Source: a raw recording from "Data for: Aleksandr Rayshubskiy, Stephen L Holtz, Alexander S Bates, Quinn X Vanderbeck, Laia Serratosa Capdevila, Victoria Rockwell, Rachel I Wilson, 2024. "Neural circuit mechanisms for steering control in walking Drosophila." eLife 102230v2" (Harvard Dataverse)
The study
The deposit holds 177 two-photon trials of the central complex in living Drosophila, from four experimental and four control flies. File names suggest GCaMP6f in E-PG compass neurons (60D05) and the ATP-gated channel P2X2 in P-EN1 neurons, with puffs (presumably ATP) meant to activate P-EN1; controls lack the P-EN1 driver. All this is inferred.

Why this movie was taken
It is one of many repeated trials, not chosen for what it shows. Top: green is channel 1 (inferred GCaMP6f), magenta is the red detector (source unknown). Bottom: green dF/F of the same field, black-red-yellow-white for 0 to 1.0; F is each pixel's 20th percentile. 250 frames, 0.2421 s each, 0 to 60.5 s. Inferred puffs at 8.9, 18.3, 32.0 and 47.5 s; substance, dose and site unrecorded. Each frame averages 3 volumes of 16 planes, so depths overlap. Smoothed, no motion correction: brain movement can change dF/F, and dim areas may be noisy. The neuropil is not named (possibly ellipsoid body, oblique); scale and orientation are unknown. Walking is not shown.

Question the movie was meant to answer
Does the green signal change over the trial, where, and does any change relate to the puff times?

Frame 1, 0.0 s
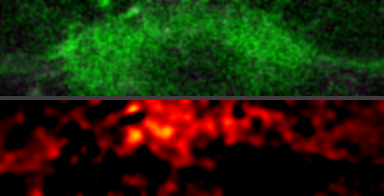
The arch of neuropil is probably part of the ellipsoid body, where E-PG compass neurons divide a ring into wedges, each wedge tied to a heading. In other work on flies, local recurrent excitation and broad inhibition hold activity in a single bump; whether ring neurons, Δ7 neurons of the protocerebral bridge, or both supply that inhibition is debated (PMC10353971). P-EN neurons carry turning signals and excite E-PGs offset to one side around the ring (PMC5440168), so an imbalance between left and right P-EN1 activity moves the bump. If P-EN1 cells here carry P2X2, puffed ATP would open that cation channel and depolarize them, testing whether they can push E-PG activity to a new place. GCaMP6f would report this as calcium rising in newly recruited wedges and falling in those abandoned.

Nearly nine seconds before the first inferred puff, the E-PG population already appears unevenly active. Raw GCaMP fills both flanks, probably from dense arbors and resting fluorescence, but dF/F is highest along the crown of the arch, skewed toward one shoulder, while the lower flanks sit near baseline. This fits a spontaneous bump at the crown, though one frame cannot establish it. The paired high and low patches beside a bright spot at that shoulder probably reflect brain displacement rather than calcium.

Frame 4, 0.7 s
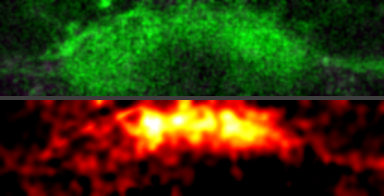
The E-PG population is becoming more active as a group, well before any inferred puff, so the circuit itself or the fly's own behaviour is probably driving it. dF/F along the crown roughly doubles over three frames. It rises first toward the shoulder opposite the earlier skew, then across the middle, and finally on the originally favoured side, leaving one continuous band of high activity. The skew noted at 0.0 s has therefore not persisted.

The lower flanks stay much lower, which fits one broad bump strengthening while inhibition holds distant wedges down. The bump widens and intensifies in place more than it travels. In other work bump amplitude grows when flies walk or turn, so a movement bout is a reasonable guess, but walking is not shown. GCaMP6f responds within a frame or so, so the steady climb suggests sustained firing, although smoothing also stretches it. Brain movement in depth could add to the rise.

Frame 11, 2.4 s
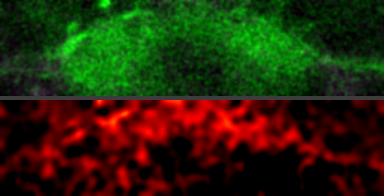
The E-PG population is quieting: the surge along the crown lasts only a second or two and ends well before the first inferred puff, so P2X2 activation need not be invoked. Crown dF/F slips from about 0.8 at 0.7 s, still forms a strong band at 1.5 s, then falls faster to roughly 0.3 to 0.4 by 2.2 to 2.4 s. The raw GCaMP signal also dims there, while both flanks keep their resting fluorescence.

The bump shrinks nearly in place: two foci briefly stand out, but neither travels and no flank brightens in exchange. A heading shift within the visible arch is therefore unlikely, though activity could have moved to wedges outside the field. Shared drive to the E-PGs probably waned, perhaps as a movement bout ended. GCaMP6f typically decays in a few hundred milliseconds, so firing probably tapered, although smoothing also slows the apparent fall. The thin bright strands along one shoulder become sharper as the crown dims, so a small depth shift may contribute.

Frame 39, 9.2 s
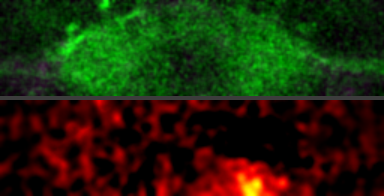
The E-PG population now concentrates its activity in a new place, about 0.3 s after the first inferred puff. The lower flank opposite the bright strands, near baseline since the start, reaches dF/F of about 0.6 to 0.7, while the crown and the shoulder above it drop to or near baseline. Raw GCaMP shifts the same way, and the strands and lateral process stay nearly in place, so brain movement alone is an unlikely cause.

This rise paired with loss fits a bump relocating: P-EN1 cells depolarized through P2X2 could excite these wedges while ring-wide inhibition silences the old ones. The onset follows the pulse closely: the crown is still active and the flank silent at 8.7 s, the crown has dimmed but the flank is still silent at 9.0 s, and the flank is bright at 9.2 s. The circuit also shifts unaided: after the crown faded by 4.6 s, a compact focus near 0.7 flashed for a single frame on the shoulder opposite the strands at 5.1 s, activity gathered on the strand-side shoulder at 7.0 s, then strengthened across the crown from 8.0 to 8.7 s. A spontaneous turn therefore remains possible, and repeat puffs are the better test.

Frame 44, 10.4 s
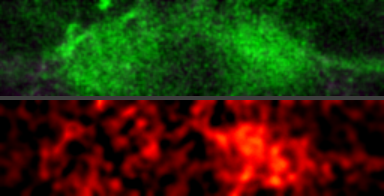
The E-PG population holds its new focus in the lower flank only briefly, then shifts activity back up toward the shoulder above it. The flank peaks near dF/F 1.0 at 9.5 s, about 0.6 s after the inferred puff, remains strong at 9.7 s, then drops to roughly 0.3 by 10.0 s. As it wanes, the silenced shoulder recovers, and by 10.4 s a broader, weaker zone of about 0.4 to 0.5 spans shoulder and flank, with raw GCaMP brightening there too.

This fits a transient P-EN1 push: as ATP clears and P2X2 current fades, the imposed drive would end and recurrent excitation would rebuild a bump in neighbouring wedges. A spontaneous turn could produce the same path. The flank loses about two thirds of its signal over half a second, within reach of GCaMP6f decay, so its cells probably stopped firing abruptly. The strands and lateral process shift by less than a pixel, so tissue movement explains little of this. The relocation noted at 9.2 s was therefore short-lived, not a lasting reset.

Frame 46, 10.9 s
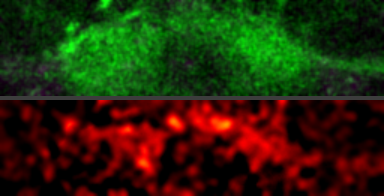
The E-PG population keeps shifting activity away from the flank occupied after the puff and back toward the crown, about 2 s after the inferred pulse. The lower flank fades first: by 10.7 s the strongest zone has withdrawn to the shoulder above it. By 10.9 s that shoulder has weakened to roughly 0.3 to 0.4, while foci near 0.5 appear at the crown and a weaker zone extends into the strand-side half.

This ordered sequence from flank to shoulder to crown fits a bump stepping through neighbouring wedges as the imposed drive wanes, returning toward where it lay at 8.0 s. A spontaneous turn would look the same. The activity also becomes broader and patchier, so the bump may be loosening rather than moving intact. The strand-side rise is seen in one frame only, and the strands change shape slightly, so a depth shift could contribute there.

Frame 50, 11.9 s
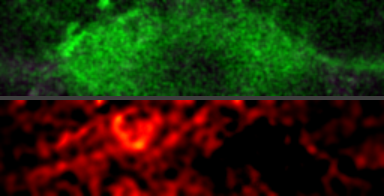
The E-PG population carries its activity past the crown into the strand-side half, while the flank and shoulder active after the puff fall silent, about 3 s after the inferred pulse. The crown foci are gone by 11.2 s, and weak, patchy activity then favours the strand-side half. The opposite side empties over several frames and sits at or below its baseline by 11.9 s, with raw GCaMP dimming there too. This persistence supports the strand-side rise that was doubtful at 10.9 s, and the crown now looks like a waypoint, not the endpoint of a return.

Silencing of one side while the other stays active fits broad inhibition with a bump that loosens, then re-forms. At 11.9 s a compact focus near 0.4 to 0.5 appears at the strand-side shoulder, but its ring-like outline and single frame leave tissue movement possible. So long after the puff, spontaneous circuit dynamics or a turn seem likelier than direct P2X2 drive.

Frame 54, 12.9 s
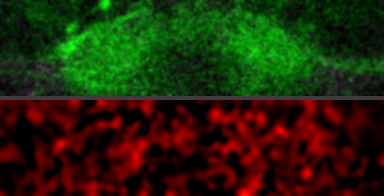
The E-PG population loses its bump over this second and settles into weak, nearly uniform activity, about 4 s after the inferred puff. The strand-side focus stays near the same shoulder for three frames, peaking near dF/F 0.6 at 12.1 s and still about 0.5 at 12.4 s. Its persistence makes real calcium activity likelier than the tissue movement considered at 11.9 s, although its changing outline is probably noise.

The focus then drops to about 0.3 by 12.6 s, while the silenced opposite side recovers and its raw GCaMP brightens. That recovery starts by 12.1 s and only reaches a patchy level of about 0.2 to 0.3, so the opposite wedges appear to be regaining resting activity rather than receiving the bump. This fits a weakening bump recruiting less ring-wide inhibition, probably as shared drive wanes, much as at 2.4 s. Activity could also have moved outside the field, and the fainter lateral process at 12.9 s allows a small depth shift.

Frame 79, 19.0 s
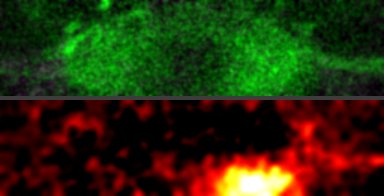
The E-PG population again gathers its activity in the lower flank opposite the strands after the second inferred puff, peaking about 0.7 s after it. From 12.9 to 17.5 s it was weakly active, with faint crown patches and a brief swell of about 0.3 to 0.4 over the opposite shoulder and flank at 15.6 to 15.8 s. At 18.2 s, in the frame around the pulse, a focus near 0.7 flared on that shoulder with the flank almost silent. The flank then rises to about 0.4 at 18.5 s and 0.9 at 18.7 s, and reaches the top of the scale at 19.0 s, with raw GCaMP brightening too, while the crown and upper shoulder fall to or below baseline.

Recruitment of the same flank after both puffs strengthens the case, left open at 9.2 s, that the pulse drives the relocation. P-EN1 terminals exciting these wedges, with broad inhibition silencing the others, would explain both the focus and the surrounding loss. However, shoulder and flank had already risen to about 0.3 at 18.0 s before the shoulder flare, so the pulse may have captured a nearby forming bump. The lateral process also brightens, but it and the strands stay within a pixel of their earlier place, so this is probably calcium in E-PG neurites rather than displacement.

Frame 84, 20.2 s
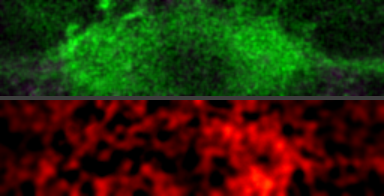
The E-PG population gives up its flank focus over about a second, and the wedges silenced around it recover, roughly as after the first inferred puff. dF/F in the lower flank falls steadily, from near 1.0 at 19.0 s to about 0.6 at 19.7 s and 0.4 at 19.9 s, without the focus sweeping through its neighbours. The crown and shoulder climb out of their silenced state from 19.4 s. By 20.2 s, 1.9 s after the pulse, a loose zone of about 0.3 to 0.4 spans flank and shoulder, with raw GCaMP brightening at the shoulder.

This fits P2X2 drive to P-EN1 cells waning, so the E-PG bump weakens, recruits less ring-wide inhibition and lets nearby wedges rejoin. The return of shoulder activity after both puffs supports a repeatable, transient push. A small spot beside the shoulder and the lateral process brighten with the focus and fade by 19.7 s while the tissue moves less than a pixel, so they are probably neurites of the recruited E-PG cells rather than signs of displacement.

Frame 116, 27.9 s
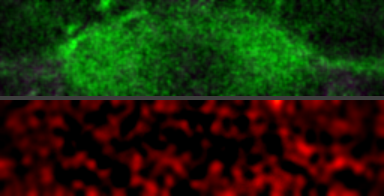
The E-PG population twice rebuilds a strong bump on the side opposite the strands without a new puff, then falls almost silent. Activity there rebounds at 20.7 s to about 0.6 and sinks to about 0.2 to 0.3 by 21.6 s. A broad zone spanning shoulder and flank then builds from 21.9 s, reaches dF/F of about 0.6 at 22.8 s, 4.5 s after the second inferred pulse, and lasts until 23.3 s, with raw GCaMP brightening to match, while the crown and strand-side half stay near baseline. It fades by 23.8 s, leaving weak crown and shoulder activity. A second focus forms lower, in the flank, near 0.7 at 26.2 to 26.5 s, and decays over about half a second; no bump remains at 27.9 s, four seconds before the third puff.

The swells and lulls make steadily fading ATP an unlikely sole cause; spontaneous dynamics or a turn fit better, although delayed network rebound is possible. The case I made at 19.0 s is therefore weaker, because these wedges can evidently be recruited without a pulse. The first bump builds and fades in place over more than a second, so it is neither noise nor a visible passage from the crown.

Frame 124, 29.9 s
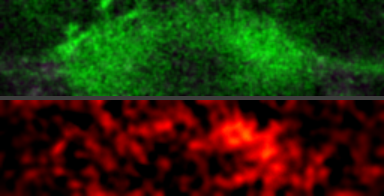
The E-PG population again forms a bump by itself on the shoulder opposite the strands, about two seconds before the third inferred puff. Activity stays weak and patchy until 28.9 s, then these wedges fall below baseline at 29.2 s, and raw GCaMP dims with them. They recover to about 0.3 by 29.6 s and reach 0.5 to 0.6 at 29.9 s, in a band running from the crown's edge down the shoulder, with raw GCaMP brightening to match. The strand-side half stays weak, and the strands hardly move, so displacement alone is unlikely.

The brief silence could mean that a bump outside the field was inhibiting these wedges, or that shared drive dipped. No bump visibly travels in from a neighbour, so recurrent excitation probably amplified activity locally, perhaps during a turn. With the event at 22.8 s, this shows that the side favoured after puffs is also readily recruited without them. The focus lies higher than the lower-flank post-puff peaks, so a shift downward after 32.0 s would be the more telling response.

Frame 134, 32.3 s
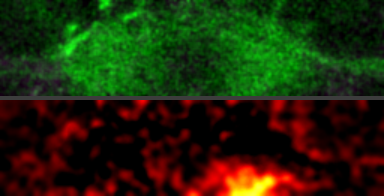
The E-PG population abruptly moves its activity into the lower flank opposite the strands, about 0.3 s after the third inferred puff, which is the downward shift proposed as the telling test at 29.9 s. The spontaneous shoulder bump had held until about 31.1 s, reaching partly down the flank, then decayed to weak, patchy activity of roughly 0.2 to 0.3 by 31.8 s, which lingers at 32.1 s. One frame later, at 32.3 s, the flank reaches dF/F of about 0.8 while the shoulder and crown fall to or below baseline, and raw GCaMP shifts the same way.

Because the earlier bump had weakened and lay higher, amplification of a forming flank bump is less likely than at 19.0 s. Three matching responses favour P-EN1 excitation of these wedges, with ring-wide inhibition silencing the rest. The focus is cut by the field edge, so its true peak may lie outside. The strands look broken and the lateral process blurs in this frame, but both stay within about a pixel of their earlier place, too little to move the focus across a shoulder's width.

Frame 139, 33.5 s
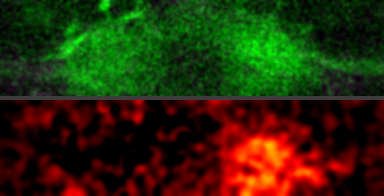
The E-PG population holds the lower-flank focus for about half a second, then lets activity spread back up into the shoulder it had silenced. The flank peaks near dF/F 1.0 at 32.6 to 32.8 s, 0.6 to 0.8 s after the inferred puff, while the shoulder stays below baseline. The flank weakens to about 0.7 by 33.0 s with the shoulder still silent. Activity then reaches the shoulder within one frame, and by 33.5 s a broad zone of about 0.5 to 0.6 spans both, with raw GCaMP brightest at the shoulder.

This order fits P2X2 drive to P-EN1 cells waning first, inhibition relaxing, and recurrent excitation carrying the bump into neighbouring wedges. The bump now overlaps its pre-puff position, so the ring may be restoring its earlier heading, perhaps from sensory input, although a turn or post-inhibitory rebound would look similar. Peak timing and upward recovery closely match the first puff, strengthening the case for a repeatable, transient push. The strands are continuous again by 32.6 s while the focus is strongest, which weakens the displacement explanation.

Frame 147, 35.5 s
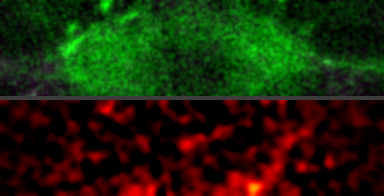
The E-PG population lets its bump collapse nearly in place, 1.5 to 3.5 s after the third inferred puff. The zone across shoulder and flank slips from dF/F of about 0.5 to 0.6 to roughly 0.3 by 34.5 s, slightly unevenly, and raw GCaMP dims until this side is no brighter than the strand-side half. The shoulder fades most, leaving a small flank remnant near 0.4 to 0.5 at the field edge at 35.2 to 35.5 s.

The strand-side half gains only weak patches, so no bump arrives there, whereas after the first puff activity moved through the crown. The slow decline resembles the second puff: the push looks repeatable, but its aftermath varies, probably with the fly's behaviour or network state. The earlier heading suggested at 33.5 s was not stably restored. GCaMP6f decay alone is too quick for this fade, so firing probably tapered as shared drive waned. The remnant could be a bump partly outside the field, or noise at the edge.

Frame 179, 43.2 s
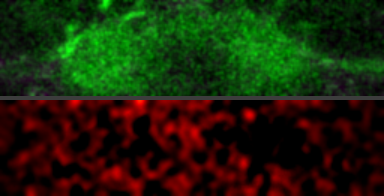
The E-PG population forms two more bumps without a puff, first in the lower flank opposite the strands and then on the shoulder, and finally empties that shoulder. The lower-flank remnant strengthens from 35.7 s to a focus near dF/F 0.75 at 36.2 s, 4.2 s after the third inferred puff, while the shoulder above falls silent, so edge noise, which I allowed at 35.5 s, is unlikely. It fades by 37.1 s, and by 38.1 s the visible arch is nearly silent. Weak, scattered activity returns from 39.4 s, and at 40.6 to 41.1 s shoulder and upper flank reach dF/F of about 0.4 to 0.55, with raw GCaMP brightening to match.

The intervening quiet makes lingering P2X2 drive unlikely for the second bump; spontaneous dynamics or a turn fit better. The focus at 36.2 s repeats the post-puff layout, low with a silenced shoulder, so the circuit's own inhibition can produce that layout between pulses, or a late echo of the puff persists. The shoulder bump then slides downward as it fades: by 41.6 to 42.0 s only about 0.3 to 0.4 remains, mostly in the lower flank, and by 43.2 s the shoulder lies at or below baseline. The strand-side half stays weak and patchy, so any inhibiting bump would probably lie outside the field.

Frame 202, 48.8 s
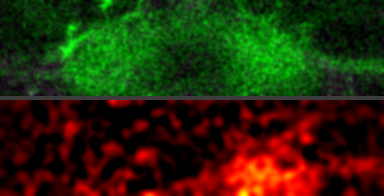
The E-PG population responds to the fourth inferred puff as it did to the other three: activity concentrates in the lower flank opposite the strands while the shoulder above falls silent. After mostly weak, patchy activity from 43.2 s, the flank reaches dF/F of about 0.7 at 47.9 s, one or two frames after the pulse, and peaks near 1.0 along the field edge at 48.1 to 48.4 s. By 48.8 s the focus is broader and weaker, at about 0.6 to 0.7, and spreads up into the recovering shoulder, with raw GCaMP brightening there too.

Four matching responses make chance spontaneous turns an unlikely explanation. Transient P2X2 drive to P-EN1 cells, followed by relaxing inhibition and spread to neighbouring wedges, fits best. The strands stay continuous and shift by less than a pixel, so displacement is unlikely. A small flank focus at 46.7 to 46.9 s and a weak patch at 47.4 s had faded by 47.6 s, so the pulse did not simply amplify a standing bump. A fly reacting to the puff by turning could also repeat; only controls lacking the P-EN1 driver would separate these.

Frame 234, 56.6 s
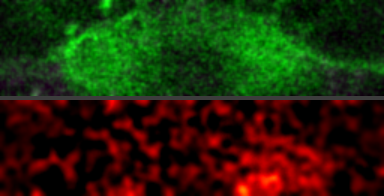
The E-PG population keeps returning to the lower flank opposite the strands for about nine seconds after the fourth inferred puff, rather than abandoning it. The broad zone shrinks to a focus at the field edge, still near 0.7 at 49.3 s, then re-expands across flank and lower shoulder at 50.5 s, again near 0.7, before weakening to about 0.3 to 0.4 by 51.5 s. A bump re-forms across the flank and lower shoulder at 52.7 to 53.9 s, near dF/F 0.5 to 0.6. By 55.4 s activity has withdrawn to the edge and the shoulder is near or below baseline; at 56.6 s the edge focus remains as the shoulder partly recovers.

This waxing and waning fits recurrent excitation sustaining a bump partly outside the field, with varying shared drive, better than steadily fading P2X2 drive. Like the focus at 36.2 s, the pattern at 55.4 s shows that a low focus with a silent shoulder does not by itself mark a puff response: its timing and greater amplitude are the better signature. Strands and lateral process change outline late, so a small depth shift may contribute.

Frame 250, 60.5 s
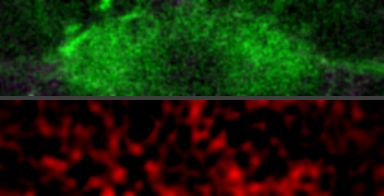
The E-PG population lets its bump dissolve and ends the trial nearly quiet, 13 s after the fourth inferred puff. The lower-flank focus, near dF/F 0.5 at 56.6 s, gives way by 57.3 s to weaker activity of about 0.3 spread across flank and shoulder, then to scattered patches by 58.6 s. A broad swell of about 0.3 to 0.4 at 59.3 s, with slightly brighter raw GCaMP, is gone by 59.8 s, so recurrent excitation probably failed to sustain a new bump. At 60.5 s only weak patches remain along the flank edge, and the shoulder is largely at or below baseline.

No visible bump replaces it, so shared drive probably fell, or activity left the field. The pulses therefore did not leave a lasting bump here. Across the trial, four prompt flank peaks support a transient P-EN1 push, while bumps between puffs show that the same wedges are also recruited spontaneously; controls must separate drive from behaviour.

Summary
E-PG neurons probably encode heading as an activity bump, kept compact by local excitation and broad inhibition; P-EN1 cells can move it. In other work, activating P-EN cells raises calcium in E-PGs (PMC5440168). If the labels are as inferred, ATP opens P2X2 in P-EN1 cells and GCaMP6f reports the E-PG response.

A surge filled the crown at 0.7 s and faded by 2.4 s, without a puff. Activity lay across the crown from 8.0 to 8.7 s, then concentrated in the lower flank opposite the strands at 9.2 s, just after the first puff, while crown and shoulder fell silent. It then moved through shoulder and crown to the strand-side half (10.4 to 11.9 s) and dissolved by 12.9 s. The same flank peaked after the later puffs, at 19.0, 32.6 to 32.8 and 48.1 to 48.4 s, and each focus weakened or spread upward within about 1 to 2 s. Between puffs, bumps appeared on that side at 22.8, 26.2, 29.9, 36.2 and 40.6 s, and flank activity re-formed at 50.5 and 52.7 to 53.9 s. The population ended nearly quiet at 60.5 s.

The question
Answered for timing, partly for cause. The green signal clearly changes, mainly at the crown early and later in the shoulder and flank opposite the strands. All four inferred puffs were followed by a flank rise within about 0.2 to 0.4 s, peaking near dF/F 1.0 at 0.6 to 0.9 s, with a silenced shoulder. Random sets of four times almost never give so large a mean rise (fewer than 1 in 1,000). The same flank responded to puffs in trials 12 and 13 of this fly. Another experimental fly (fly 23, trial 2) also responded, at a different place in its field, whereas the one driverless control trial examined (fly 02, trial 1) showed no consistent change at six puffs. Strands and lateral process moved by less than a pixel, so displacement is an unlikely cause here. Against a simple reading, puff-free bumps used the same side, once with the same silenced shoulder (36.2 s, near 0.75), and a shoulder focus flared around the second pulse. P-EN1 drive is the best-supported cause, but with one control trial, unrecorded substance and unseen walking, a turn provoked by the puff is not excluded.

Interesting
1. The flank was recruited whether activity just beforehand lay at the crown (8.7 s), on the shoulder (18.2 s) or was weak and patchy (32.1 s, 47.6 s), and again in two other trials of this fly. Local P-EN1 drive may therefore set a destination rather than a fixed step. Confident of the pattern, moderately of the cause. Test: move the puff site and vary starting bump position, with more driverless controls.

2. After the first response, activity crossed the crown; after the others it waxed and waned on the same side. Network state or behaviour may decide whether an imposed bump travels. Low to moderate confidence, with few events and a partial view. Test: image the whole ring while tracking walking.

3. After about 13 s, strong bumps favoured the side opposite the strands, even between puffs. Typical flank fluorescence also crept up, from roughly 0.7 to 0.8 of its trial median before the first puff to about 1.0 later, as the crown's declined, while the strand-side flank hardly changed. This could reflect a preferred heading, lasting bias from stimulation, or slow depth drift. Low confidence. Test: compare long no-puff trials and controls, with motion correction and a stable reference label.

